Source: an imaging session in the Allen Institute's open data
# A motor cortex neuron earns water by joining a surge the circuit already made

In this session a mouse could pull a water spout towards its mouth by activating one chosen neuron in motor cortex. The quickest way to drink was for that neuron to fire as soon as each trial began. Instead it stayed quiet for about four and a half seconds while the spout crept closer, and then it burst, just after the surrounding network had switched on.

That network surge was not new. Largely the same cells had surged together minutes earlier, with no task running. In the task the surge came about once per trial, and within two minutes the chosen neuron's part in it grew more than that of any other cell. Later its part shrank again. On two trials near the end, the network surged and the mouse licked while the one neuron that mattered stayed almost silent.

## The circuit and the experiment

Layer 2/3 of motor cortex is a recurrent network that combines sensory, thalamic and other cortical input and drives the deeper output layers. A brain-computer interface poses it a hard problem. Reward depends on a single "conditioned" neuron, and nothing tells the brain which one. In published work on this task, mice raised that neuron's activity within tens of trials while most of its neighbours changed little (Daie and colleagues, 2026, bioRxiv preprint).

Here 779 cells were imaged 58 times a second, 122 micrometres deep in primary motor cortex, near the top of layer 2/3. The mouse was a head-fixed, water-restricted, nine-month-old female of the Ai230 line, which carries the calcium indicator XCaMP-G. Her records do not say which cell classes were labelled or how much training she had had. Activity is given as the percentage rise in fluorescence above baseline, an indirect measure of firing.

After 103 seconds of rest came 75 trials in under 13 minutes. A trial could start only once the conditioned neuron had been quiet for a fifth of a second, whereupon the spout withdrew and a sound cue followed. The spout then advanced at a speed set by the conditioned neuron's brightness, and had ten seconds to travel 7 millimetres. The gain linking brightness to speed was cut to about half its starting value at trial 13, and to about a third at trial 32. The mouse earned water on each of the first 66 trials and on three of the last nine. Unless stated otherwise, timings describe the steady stretch from trial 14 to trial 66.

One detail shaped the session. The threshold for moving the spout lay below the neuron's resting brightness, so the spout crept forward even when the cell was quiet. Creep alone would have delivered it in about 5 seconds at the first gain, 9.5 at the second and 12 at the third. Only from trial 32 did success really depend on the neuron firing.

## The conditioned neuron waits, then bursts once

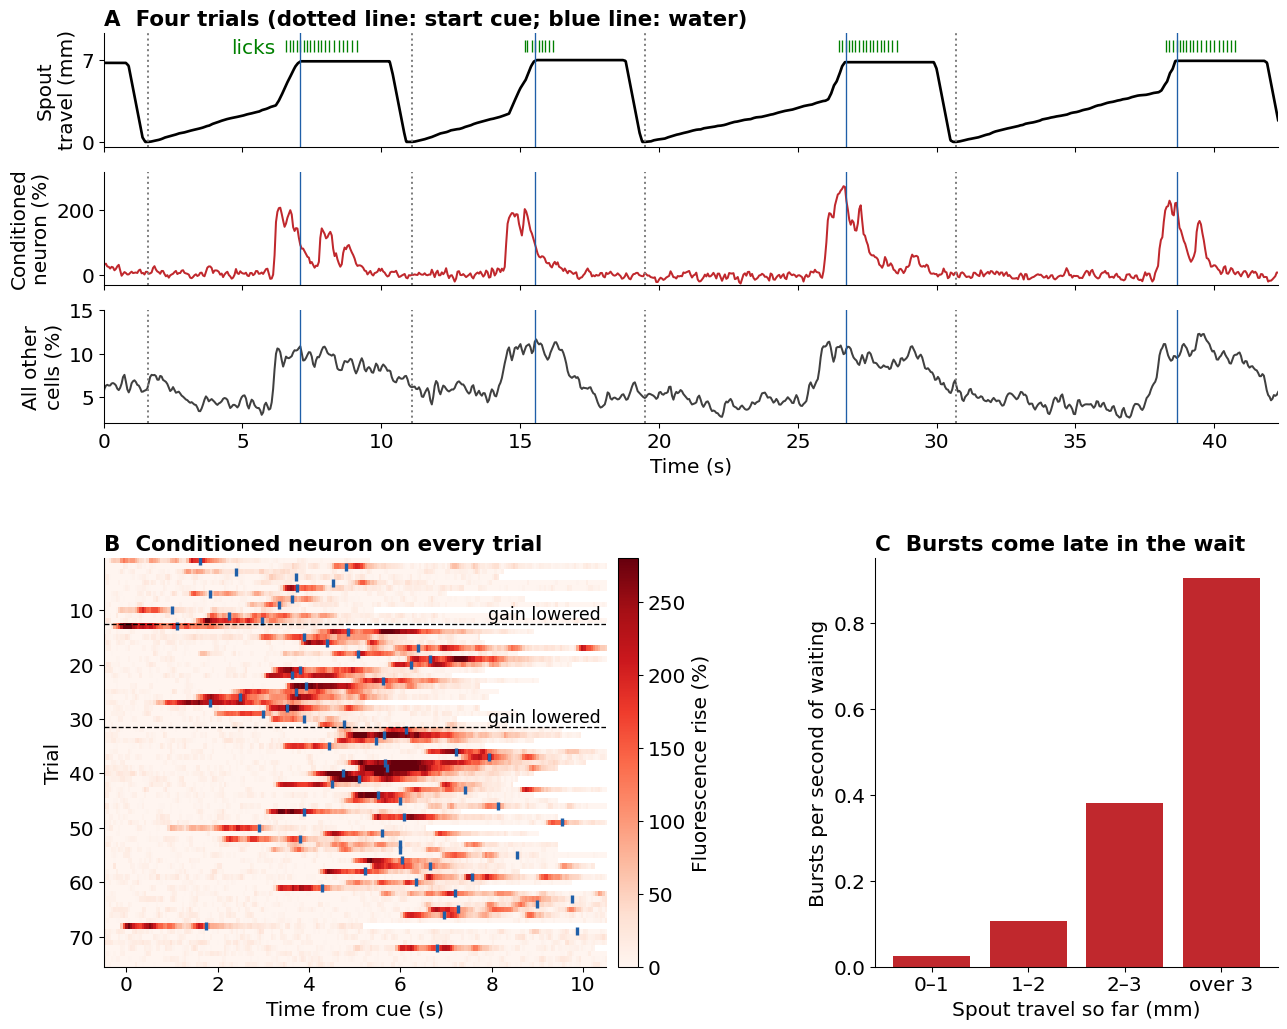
The conditioned neuron produced almost exactly one burst per trial, typically peaking about 220% above baseline. The rules made it quiet just before the cue, but nothing required it to stay so. Yet the burst began a median of 4.5 seconds after the cue, and came within the first second on only 2 of 53 trials. It lifted the spout's speed from under 1 to nearly 5 millimetres per second. The first lick touched the spout 0.7 seconds after burst onset, and water came 1.1 seconds after. The tongue could reach the spout only over its last 2 millimetres, so mouth movements may have begun earlier.

These bursts did real work. At the lowest gain the neuron delivered the spout on 35 consecutive trials, in a median of 5.9 seconds. Its resting activity, replayed at that gain, would have succeeded 49% of the time, and its activity from the first ten trials 71% of the time. Part of that gap arose because the quiet cell had drifted 4 to 5% brighter, which sped the creep; allowing for this, the figures become about 70% and 90%. Timing added little, since the neuron's activity from those 35 trials still succeeded 96% of the time when replayed from random moments.

The neuron became steadily more likely to fire as the spout approached. It burst at 0.02 times per second of waiting during the first millimetre of travel, and at 0.9 times per second beyond the third. When the second gain cut slowed the creep, the median wait lengthened from 3.3 to 4.8 seconds. The spout's position at burst onset barely moved, from 2.8 to 2.7 millimetres.

One possible mechanism is a loop through the apparatus. The mouse senses the approaching spout and gets ready to drink, this recruits the neuron, and the neuron pulls the spout the rest of the way. In the published apparatus a pole on the spout lets the whiskers sense its approach. This remains a guess, because an internal timer that slowed as the mouse drank its fill fits the waits equally well.

## The network ignores the cue and switches on just before the burst

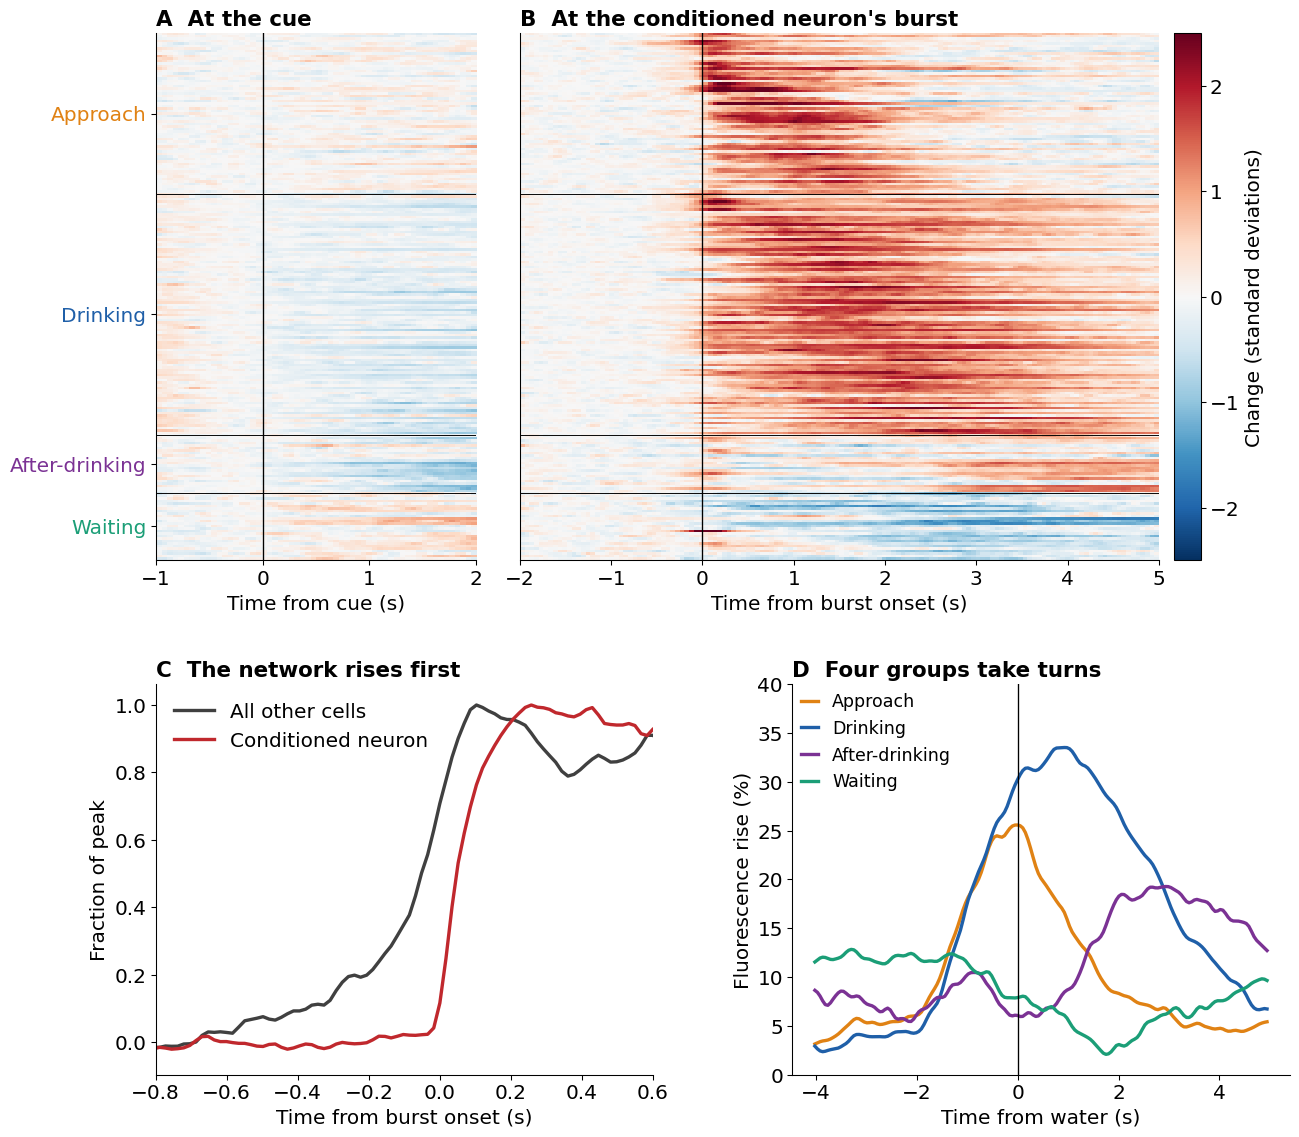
The start cue left almost no trace. At most about 1% of the cells rose reliably in the following half second, each by a few percent, and no cell gave a distinct transient. Cells active at the previous reward simply went on fading. This differs from the published study, in which many neurons responded to the cue. The sound here was logged as a brief 300-hertz signal, low for a mouse's ears, so she may barely have heard it. Even a cue she heard carried little news, since the spout had just withdrawn. Early on, the network did seem to react to that withdrawal: a surge followed it at 5 of the first 12 changes of trial, against 1 of 53 in the steady stretch.

Activity around the burst was widespread. From one second before water to two seconds after, 47% of cells rose more than chance timing would allow. In 17% the rise exceeded 10%. Another 19% fell, but most of these did so only relative to the brightening tissue around them; 8% of all cells dimmed outright, about half of them reliably. The remaining third showed no reliable change. Their signals were generally weak, so sparse firing could have been missed.

The conditioned neuron was the strongest responder, but it did not lead. The other cells together reached half of their rise about a tenth of a second before it did, and were ahead on 51 of 53 trials. Of the 169 other cells with large rises, 99 were ahead of it, some by about half a second. Nearly two thirds rose within a quarter of a second of it, and their order was repeatable between separate sets of trials (rank correlation 0.80).

The surge therefore cannot begin as a reaction to the spout speeding up, since the spout waits for the conditioned neuron. Nor does it look like an imaging artefact. The moving spout did seem to shake the image, but the shaking came after the cells had risen, and the spout's withdrawal shook it too, usually without a surge. Stricter removal of background glow still left 38% of cells rising.

The probable cause is a shared input, amplified by local excitation, that carries many cells over threshold together. The conditioned neuron is a slightly late member of this crowd. Its rise looks more abrupt than the network's in the figure largely because the trials are lined up on it.

## Four groups of cells take turns

The 210 cells with the clearest signals fell into four broad groups, shown in the figure above. The groups shade into one another, and the first two are really halves of one continuum, but 87% of cells kept their group on trials that had not been used to define it.

Sixty-four approach cells, including the conditioned neuron, were most active between burst onset and the arrival of water, and then fell quickly. Ninety-six drinking cells rose at about the same moment but peaked one second after water and faded over several seconds. They were at least as active during the one long bout of licking that earned nothing, which suggests that they follow the act of drinking more than the water itself.

Twenty-three after-drinking cells were low when water arrived and peaked 2.6 seconds later. Licking typically stopped at 1.2 seconds, so these cells mark the aftermath of the action.

Twenty-seven waiting cells were the mirror image of the drinking cells. They held a steady level of about 12% while the spout crept, dropped to about 3% during drinking, and recovered over the next few seconds. The drop was just as clear without any background correction. As a group they did not ramp up before the burst. They were nearly as active, at about 10%, in the quiet moments of rest and on late trials that the mouse let pass, and they dipped in resting surges too.

These cells thus seem to be active whenever the network is calm, whether or not water is on its way. One plausible mechanism is that the surge recruits local inhibition, which silences the waiting cells and holds back the after-drinking cells until it subsides. Inhibition was not measured here.

## The surge already existed at rest

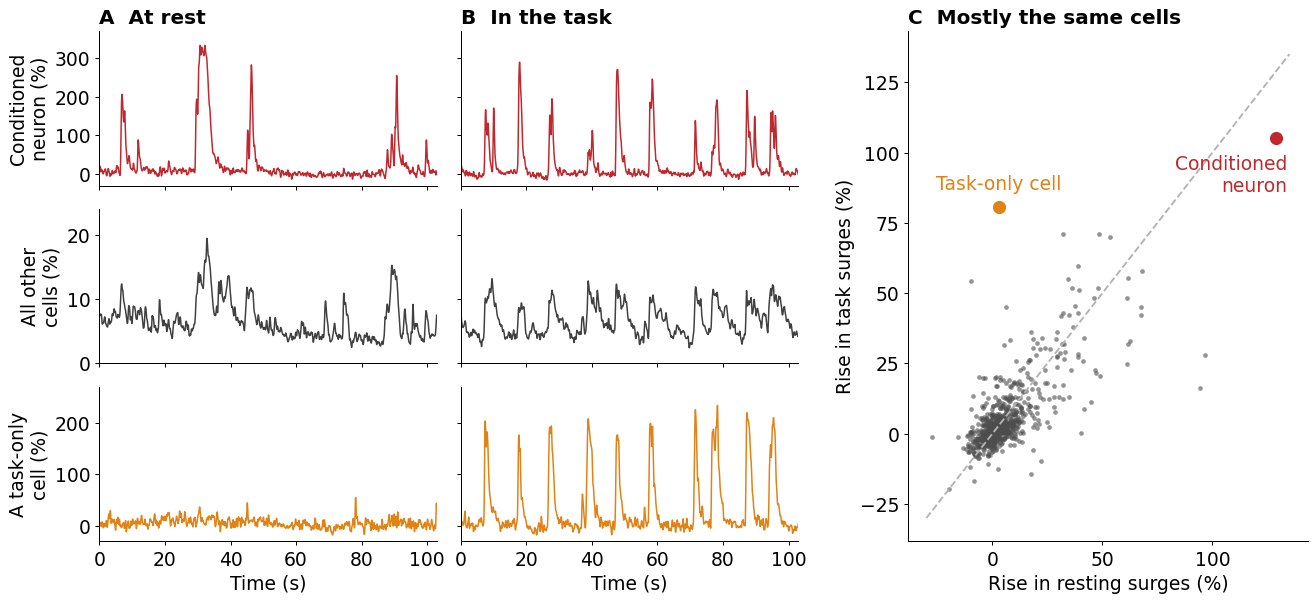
Before the task began, the conditioned neuron gave four large bursts, each accompanied by a network surge. They peaked between 220% and 350%, and the biggest was as large as anything the cell later did for water. Its average activity was nearly the same at rest and across the task, 28% against 30%. What differed was the schedule. Counting smaller bursts too, the cell fired about three times a minute at rest, at irregular intervals, and about six times a minute in step with the trials.

The other cells took much the same parts in both settings. A cell's rise in resting surges predicted its rise in task surges, with a correlation of 0.71 across the population. The match was close but incomplete, since four task surges predicted the remaining ones at about 0.9. Of 68 other cells that rose by more than 20% in the task, 57 reached at least half of that size at rest. Pairs of cells that fluctuated together at rest also did so in the task (correlation 0.69 between the two sets of pairings).

Seven of the 68 were exceptions, reaching less than a fifth of their task response at rest. The clearest was the second strongest responder in the whole field. It fired on 52 of 53 trials, yet rose by only 3% in resting surges against 81% in task surges. Such cells may receive something that only the task supplies, such as contact with the spout or the expectation of water.

Earlier interface studies, reviewed by Daie and colleagues, found that fast learning largely preserves the correlations already present in motor cortex. This session fits that picture. The resting surges probably accompanied spontaneous movements, since movement-related activity is known to be widespread, especially in motor regions (Wang and colleagues, 2025, Nature Neuroscience). If so, the mouse worked the interface with an action she already had. No record of body movement or pupil size was available, so movement and arousal cannot be told apart.

## Within the surge, the conditioned neuron grows most

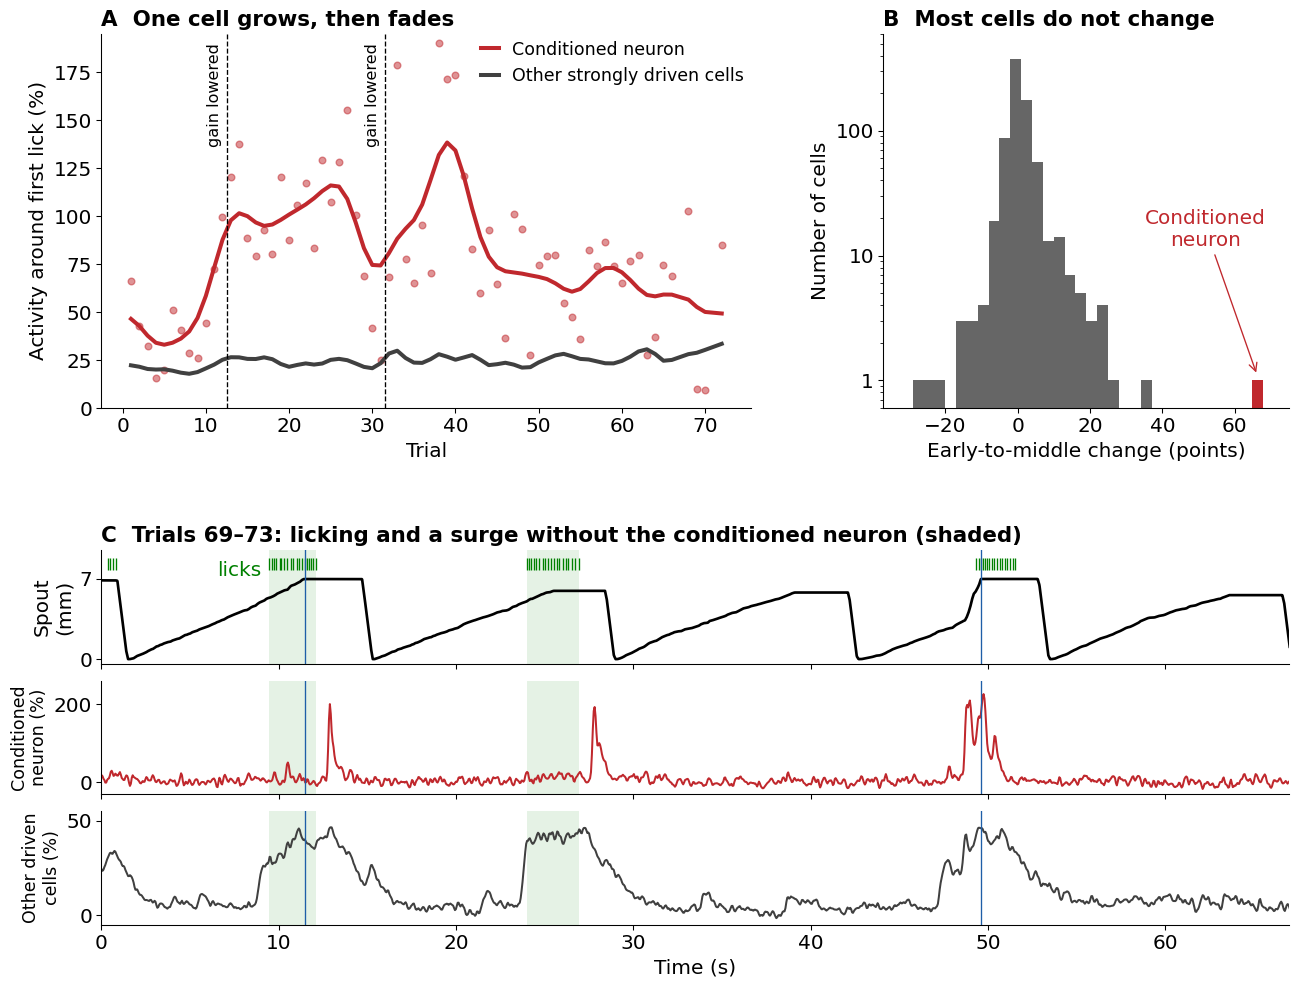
A shared surge might suggest that the mouse could only turn the whole network up or down. The change was much more selective than that. In the 3.5 seconds around the first lick, the conditioned neuron averaged 37% on trials 1 to 10 and 103% on trials 21 to 45. The growth began on trials 11 and 12, less than two minutes into the task and before the first gain cut.

This gain of 66 percentage points was the largest among all 779 cells, and in proportion to starting level it ranked third among the clearly active ones. The runner-up gained 36 points, and 94% of cells changed by less than 10. The 135 other strongly driven cells went only from 20% to 25%. Even the conditioned neuron's 20 closest partners at rest went only from 24% to 29%.

More licking does not explain the growth, since licks around each reward fell from about 14 to 11. The glow surrounding the cell changed little, and its own baseline drifted by only a few percent. Meanwhile the strongly driven cells grew quieter between surges, dimming by 15% against 6% in inactive cells. The network was settling into a sharper alternation of waiting and acting.

Two mechanisms could produce such selective growth. Reward might strengthen the inputs active just before it, and the published study did find changes in local connectivity with learning. Alternatively, the mouse might have favoured a variant of her movement that suits this cell, with its firing threshold turning a small change in input into a large change in output.

The evidence for learning has limits. The neuron regained a burst size it had already shown at rest, so the weak first ten trials could be the unusual period. Its growth also began while creep alone guaranteed water. And its lead did not last: by trials 51 to 66 it had fallen back to 65%, and its gain over the opening trials ranked thirteenth.

## The burst fades, and a surge does not guarantee it

The fading took more from the burst's tail than from its start. Between trials 13 to 41 and trials 42 to 66, activity in the burst's first second fell by about a quarter, and in the next two seconds by nearly half. Activity shortly after water, which earned nothing, fell from 101% to 33%. This need not be economy. Weaker bursts at a lower gain took longer to bring the spout, so water came later in the burst, 1.3 seconds after its onset instead of 0.8.

Trials 69 and 70, shaded in the figure above, were more revealing. The spout crept within reach, and the mouse licked 19 times on each. The strongly driven cells rose by 25% and 34%, against a usual 27%, although the pattern across cells was less typical than on most trials. Yet the conditioned neuron averaged only about 10% during the licking. Both times it burst about 0.7 seconds after the last lick, too late to help. Creep alone rescued the first of these trials, and the second failed. Trials 4 and 5, before the neuron's growth, had also brought licking and a surge with no burst before the water.

A few trials are thin evidence, but they show that licking and a full-sized surge are not always enough to fire this cell. It may depend on a further input, perhaps tied to a forelimb or postural adjustment that usually comes before drinking but can also follow it. An input of that kind would also give learning a way to change this cell while sparing most of the others.

On five other late trials the spout crept 5 to 6 millimetres without drawing a burst or a lick, so its approach is no automatic trigger. The neuron was still capable, since it burst normally on trial 72. The simplest guess is that thirst was waning.

## What this session adds

In this one mouse, control of a single neuron had two parts. The neuron's bursts came within a surge that the circuit already produced at rest, and that usually arrived seconds into the spout's approach with no sign of being driven by the cue. The neuron's share of that surge varied separately: it nearly tripled, shrank again, and on two late trials almost vanished. A neuron can thus be singled out by how much it changes while still firing as one of a crowd. Whether its synapses changed, or the mouse changed how she moved, this recording cannot decide.

